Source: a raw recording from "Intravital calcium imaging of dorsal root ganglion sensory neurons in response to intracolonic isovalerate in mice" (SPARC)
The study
The authors image the intact, surgically exposed L6 dorsal root ganglion of isoflurane-anaesthetised NaV1.8-GCaMP6s mice by confocal microscopy, at baseline and after isovalerate (200 μM) is delivered into the colon through a rectal catheter. A separate group receives alosetron, a 5-HT3 receptor antagonist, 10 minutes before isovalerate. The dataset covers 22 males and 16 females.

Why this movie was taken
It is one of many recordings made to test whether isovalerate in the colon changes sensory neuron activity and whether serotonin signalling is involved. This mouse is in the isovalerate enema group, without alosetron. Grey shows GCaMP6s in NaV1.8 neurons, brighter when calcium rises. Single view, 374 frames, about 1 per second, 0 to about 379 s; 1.66 µm per pixel. When the enema is given, and whether this file is baseline or treatment, is not recorded. Frames are lightly smoothed, gamma 0.7, with one contrast for the whole movie; movement is not corrected, so shifts of the tissue or focus can change brightness. It was not chosen for what it shows and may be uneventful.

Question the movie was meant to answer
Does calcium change in any neurons of the ganglion during the recording, and if so in which, when and how often?

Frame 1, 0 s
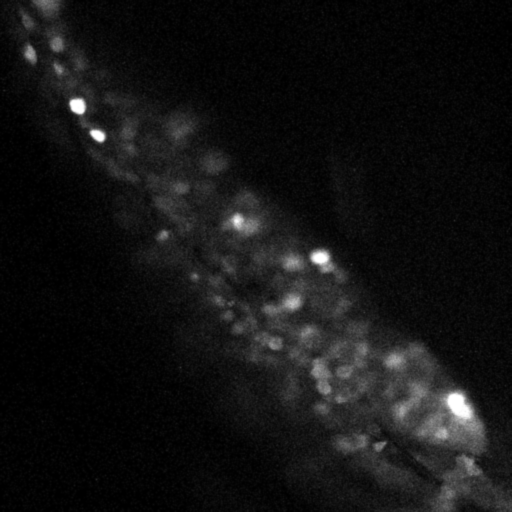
The L6 dorsal root ganglion holds the cell bodies of sensory neurons, each with one axon branch running to the periphery and another into the spinal cord. Some L6 neurons supply the colon through the pelvic nerve, while many others serve skin, muscle or other pelvic organs. GCaMP6s is confined to the NaV1.8 population, mostly nociceptors. When spikes from the periphery invade the soma, voltage-gated channels admit calcium and the reporter brightens, then fades over seconds as calcium is cleared.

The experiment probes a gut-to-nerve relay. In other work, isovalerate, a microbial fatty acid, stimulates enterochromaffin cells to release serotonin, which excites nearby afferent endings through 5-HT3 receptors. Only a small subset of these somata would be expected to respond.

At this moment most labelled neurons look dim, consistent with low resting calcium; a few have a darker centre, probably the nucleus, which largely excludes GCaMP. A handful are far brighter: two at the ganglion's narrow end, one on its mid-flank and a closely packed group, probably two cells, near its broad end. They may be firing, but strong expression or sustained calcium loading from injury would look the same in one frame. Only a rise and fall over time can separate these.

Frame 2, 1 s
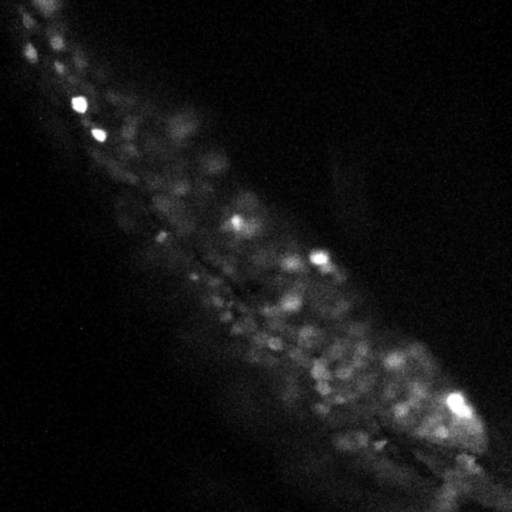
No neuron shows a convincing calcium change over this second. The bright cells at the narrow end, on the mid-flank and near the broad end all stay bright, and the dim majority stay dim. That does not yet separate firing from steady high calcium or strong expression, because GCaMP6s typically takes a second or more to fade after a burst of spikes, and the brightest somata are at the display limit, where small changes would be hidden.

What did change is the tissue's position: the ganglion flexed slightly, its narrow end and middle moving in different directions, and a thin dark track sharpened between cells along one flank. The track is probably a small blood vessel or a connective-tissue cleft, neither of which carries the reporter, coming into focus. Breathing or pulse is the likely cause in a living animal, so faint brightening in single cells here is best read as focus shift.

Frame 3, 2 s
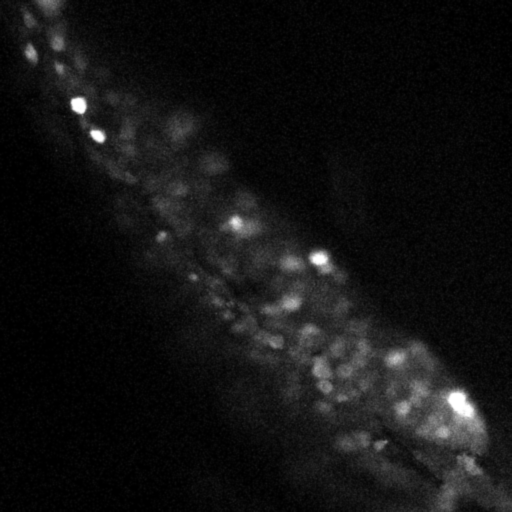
No neuron fires detectably over this second: the bright somata hold their level and the dim majority show no rise that stands apart from their neighbours. Two seconds without decay in the brightest cells leans slightly toward steady high calcium or strong expression, but GCaMP6s fades slowly, and repeated spiking could hold it up just as well.

The ganglion is still being moved, probably by breathing or pulse. Its narrow and broad ends shift in opposite directions, a small stretch or tilt, while the cleft along the mid-flank blurs again after sharpening a second ago. In the broad half, several medium-sized somata come into crisper focus, and one in a small column of cells now shows a dim centre inside a brighter rim. That is the pattern expected when the optical plane cuts through a nucleus that largely excludes GCaMP, so its altered look reflects the depth of the slice rather than calcium entry.

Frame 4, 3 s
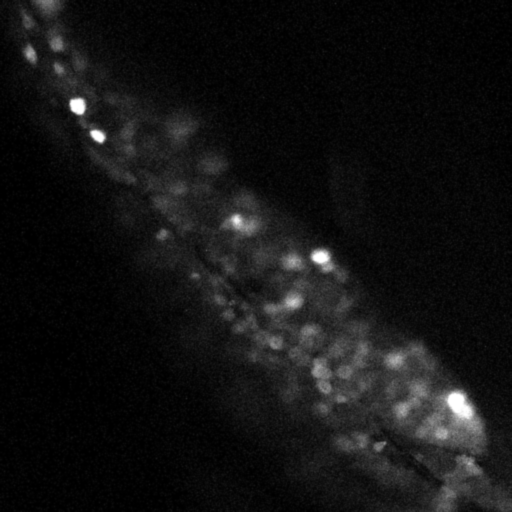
No neuron shows a calcium transient over this second. The brightest somata at both ends and on the mid-flank hold their level, and the dim population stays near its earlier brightness, so any ongoing firing is either absent or too weak or too steady to show as a rise.

The ganglion is moving back and forth rather than drifting. The dark cleft along the mid-flank, sharp at 1 s and blurred at 2 s, is crisp again, and a similar dark line sharpens beside the broad end. A mouse under isoflurane often breathes about once per second, close to the frame rate, so successive frames probably catch different phases of the breath.

In the small column of somata, the upper one now separates into two touching cells, and the lower one keeps its dim centre and brighter rim. Both fit a changed optical slice through closely packed neurons, with no need for calcium entry.

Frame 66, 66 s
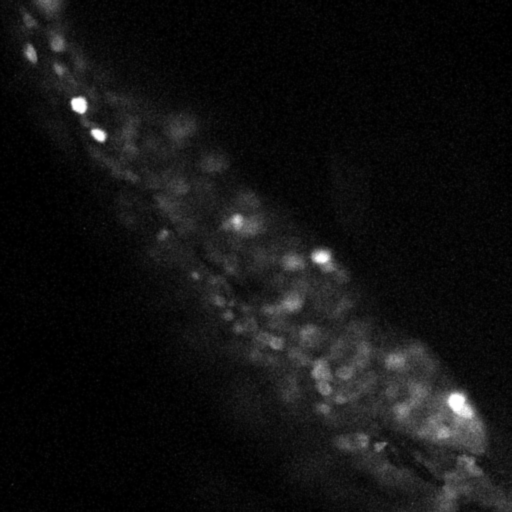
At least two neurons in the broad half fire briefly during this minute, then return to rest. A soma next to the brightest broad-end pair rises by a little over a third at about 23 s and fades within about 4 s; another, in the crowded middle of the broad half, does much the same at about 31 s. Tissue around each stays level and each rise outlasts one cycle of the tissue's motion, so calcium entry from a short burst of spikes fits better than breathing. They fire apart, with no sign of a shared trigger. Such sparse firing could be spontaneous or driven from skin, muscle or a pelvic organ.

By 66 s no labelled neuron is in a lasting new calcium state. The few brightest somata at the narrow and broad ends stay bright, which now favours strong expression or chronically raised calcium over a single burst, with steady firing still possible. Neurons along the outer flank, including the mid-flank cell's fainter partner, dim slightly, while those beside the cleft hold almost level. A loss confined to one side fits a slow tilt or focus drift better than uniform bleaching.

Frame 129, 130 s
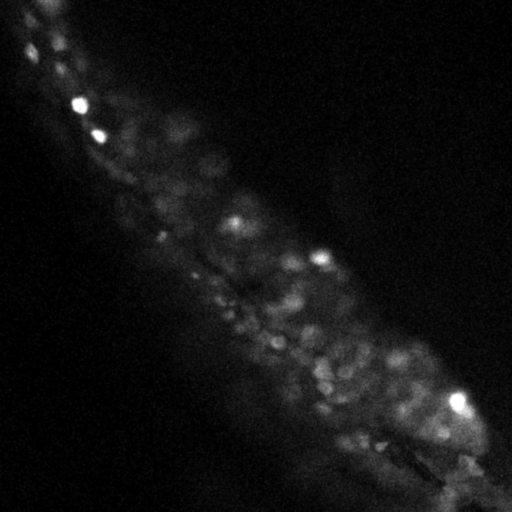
A volley of firing sweeps through the broad half of the ganglion between about 78 and 95 s. The upper soma of the small column brightens to the display limit within one second at 78 s, and over the next ten seconds at least six others join it: several medium somata nearby, one near the broad end, and a small body within the dark cleft that more than triples. Several show two rises in common, near 79 and 86 s, and settle by about 100 s. Their neighbours stay level and the tissue does not jump, so this is calcium entry, not motion. A common peripheral input, or spread of excitation within the ganglion, probably recruited them together; in nerve-injured ganglia, adjacent neurons are known to fire in clusters [PMC12140901].

A second, slower group follows. From about 95 to 117 s a labelled cell or small cell group across the cleft more than doubles in signal, as a soma near the broad end and another beside the cleft rise more gently. Single somata then flash at about 109 and 123 s, and one in the middle of the ganglion flickers near 108 and 119 s. By 130 s nearly all are back at rest. Isovalerate could have driven this, but the enema time is unknown.

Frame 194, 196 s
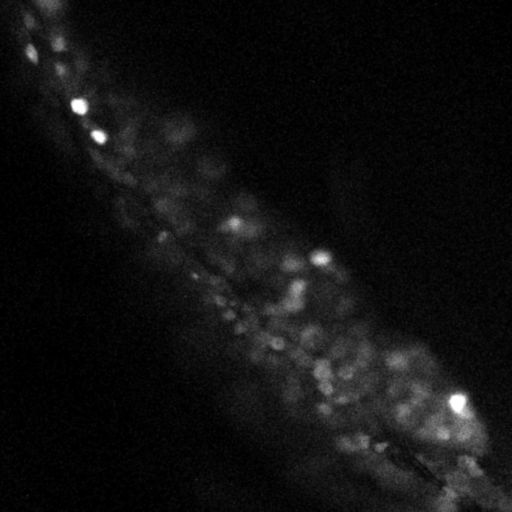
One neuron in the middle of the ganglion has been firing repeatedly. Its soma, dim at 130 s, brightens from about 140 s, jumps to more than three times its resting signal at 150 s, decays over about 15 s, then rises again near 172 s and stays two to three times above rest through 196 s. The steep rise and slower fall are those of calcium entering during spikes and then being cleared, and the moderately bright neighbour touching it does not follow, so focus drift cannot explain it. Bursts arriving before the calcium from the last has gone would hold the soma up like this, as would slow clearance.

The labelled cell or cell group across the cleft rises more weakly at about 159 and 166 s. The soma beside the brightest broad-end cell begins to brighten at 195 s; having flashed alone earlier in the recording, it is probably firing again rather than crossing the focal plane.

These neurons act at different times, with no volley like the earlier one. Sparse, repeated firing is what a few colonic afferents would produce, but spontaneous firing or input from another organ would look the same, and the enema time is unknown.

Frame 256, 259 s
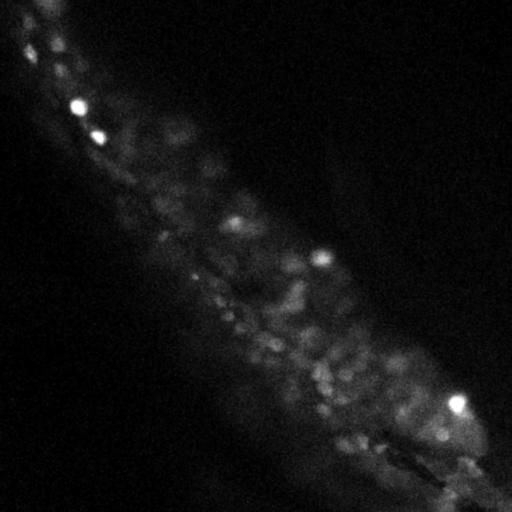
Several neurons fire in loose succession between 196 and about 230 s, many of them members of the earlier volley. The soma beside the brightest broad-end cell peaks near 196, 203, 215 and 220 s. A soma in the crowded broad half roughly doubles at 199 s and rises again at 222 s; the column's upper soma adds a small rise at about 199 and 205 s; and the small body in the cleft again nearly triples at 211 s and fades within about 6 s. The cell or cell group across the cleft is active from about 220 to 233 s. Recurrence in the same cells suggests that they share an input, but the spread in time is wide enough that chance overlap remains possible.

The mid-ganglion neuron falls to near rest by about 218 s, then is driven up again at about 229 and 245 s. It is low at 256 to 259 s only because the sample lands in a gap between episodes. Its calcium is evidently cleared and reloaded over tens of seconds, consistent with repeated bursts.

Neurons along the outer flank, including the mid-flank cell, continue to dim while cells beside the cleft hold, which still favours slow focus drift. No sustained, widespread rise appears.

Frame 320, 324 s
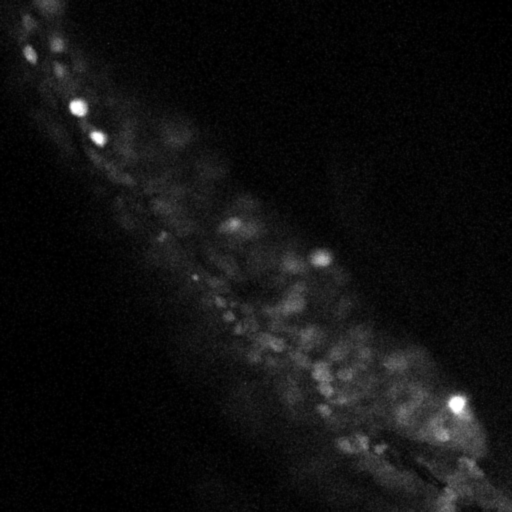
The mid-ganglion neuron keeps firing in episodes: its calcium rises near 261, 283 and 314 s, roughly doubling each time, and is still falling back as the interval closes at 324 s. Each rise is followed by a decay over roughly ten seconds or more, so the cell is being reactivated rather than holding a steady raised level. An afferent following intermittent input, or a soma that bursts spontaneously, would both do this.

Elsewhere activity is sparse. The cell or cell group across the cleft rises by about a third at 286 s, a dim, out-of-focus cell on the far side of the ganglion's long cleft brightens at about 289 s, and the soma beside the brightest broad-end cell flashes at about 292 s. These three follow one another within seconds, but so few events cannot show that they are linked.

The brightest somata at the narrow and broad ends remain at the display limit after more than five minutes, which fits strong expression or chronic calcium loading better than a discrete response. The mid-flank cell and other outer-flank somata are dimmer, again without loss beside the cleft, so slow change in the depth of the optical slice explains them without coordinated calcium clearance. The ganglion shows no sustained, population-wide activation.

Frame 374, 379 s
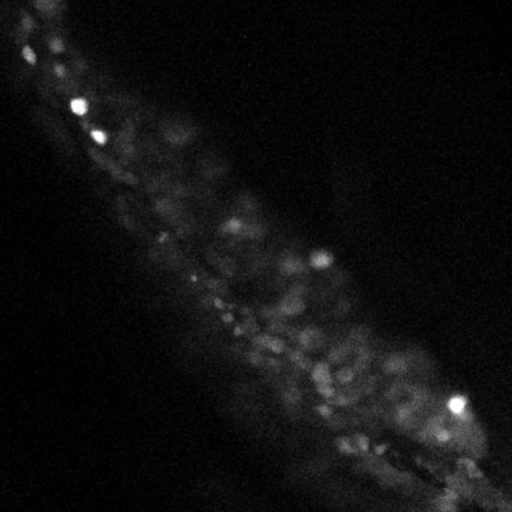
A few neurons go on firing to the end. The soma beside the brightest broad-end cell flashes at about 333 s and then, at about 362 s, doubles its signal in its strongest transient of the recording, lasting about 6 s. The mid-ganglion neuron rises again at about 361 s and is nearly back at rest by 379 s, so the two peak together here, though they have mostly fired at different times. The out-of-focus cell beyond the long cleft brightens at about 346 s, and the cell or cell group across the broad-end cleft rises weakly at about 351 s. The last few seconds are quiet.

The brightest somata at both ends stay at or very near the display limit, best explained by strong expression or chronic calcium loading, though tonic firing is not excluded. The mid-flank cell and several outer-flank somata have fallen to about half their starting signal or less, while cells beside the cleft have lost a fifth or less. That unevenness argues against uniform bleaching and favours slow focus drift as the main cause. Across six minutes activity is sparse and episodic apart from the one early volley, with no sustained, population-wide activation, and nothing here times it to isovalerate.

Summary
NaV1.8-expressing sensory neurons in L6 admit calcium through voltage-gated channels when spikes invade their somata, and GCaMP6s reports this as a rise and slower fall. Most labelled neurons stayed near rest, but about fifteen sites fired. After two isolated transients (23 and 31 s), a volley at about 78–95 s recruited at least seven cells in the broad half, several with shared rises near 79 and 86 s. A slower group followed at about 95–117 s, including a labelled cell or cell group across the cleft. Later firing was sparse, with a looser run at about 195–233 s that reused several volley cells.

One mid-ganglion neuron was silent until about 105 s, then rose about a dozen times to the end. The two narrow-end somata and one broad-end soma stayed at or near the display limit, fitting strong expression or chronic calcium loading. Outer-flank somata lost about half their signal or more while cells beside the cleft changed little, mainly slow focus drift.

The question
Yes. Calcium rose and fell in individual neurons while adjacent cells stayed level, which excludes whole-field motion. The main repeaters were the mid-ganglion neuron (peaks near 108, 119, 150, 172, 229, 245, 261, 283, 314 and 361 s, raised between 172 and 205 s), the soma beside the brightest broad-end cell (about ten, at 23, 72, 84, 196, 203, 215, 220, 292, 333 and 362 s) and the structure across the cleft (97–117, 159–166, 220–233, 286 and 351 s). Most volley cells fired only then; three fired again at 199–222 s. The count is a minimum, because dim or saturated cells may hide transients. With no enema time, nothing here can be tied to isovalerate or serotonin. Other recordings from the dataset, including two alosetron mice, also contain many transients, so firing alone is not a treatment effect.

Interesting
1. The volley grouped more cells than random timing of the same transients would predict, and it did not recur in a second recording of this ganglion. A shared organ event, arriving isovalerate, or coupling between neurons within the ganglion could cause it; clustered firing is known in nerve-injured ganglia [PMC12140901]. A comparable volley appears in an alosetron mouse, so it need not depend on 5-HT3 receptors. Confidence in the volley is high, in its cause low. Time-stamped enema and vehicle delivery, with nerve block by lidocaine, would separate these.

2. The mid-ganglion neuron and the structure across the cleft were active repeatedly in this and the second recording. From 101 s the structure's episodes came roughly every 55–70 s, but few were seen and none preceded 95 s. They may be ongoing spontaneous activity or afferents following slow bladder or colon contractions. Confidence in repeated firing is high, in the rhythm low. Bladder and colonic pressure records, with retrograde labelling from the colon, would test it.

3. The broad-end and mid-flank partners dimmed to less than half. In the second recording several outer-flank somata were bright again relative to cleft-side cells, as refocusing would produce, but these two partners stayed low. Bleaching or recovery from surgical calcium loading may add to focus drift in them. Confidence is low. Volumetric imaging with a calcium-insensitive red reference would separate these.

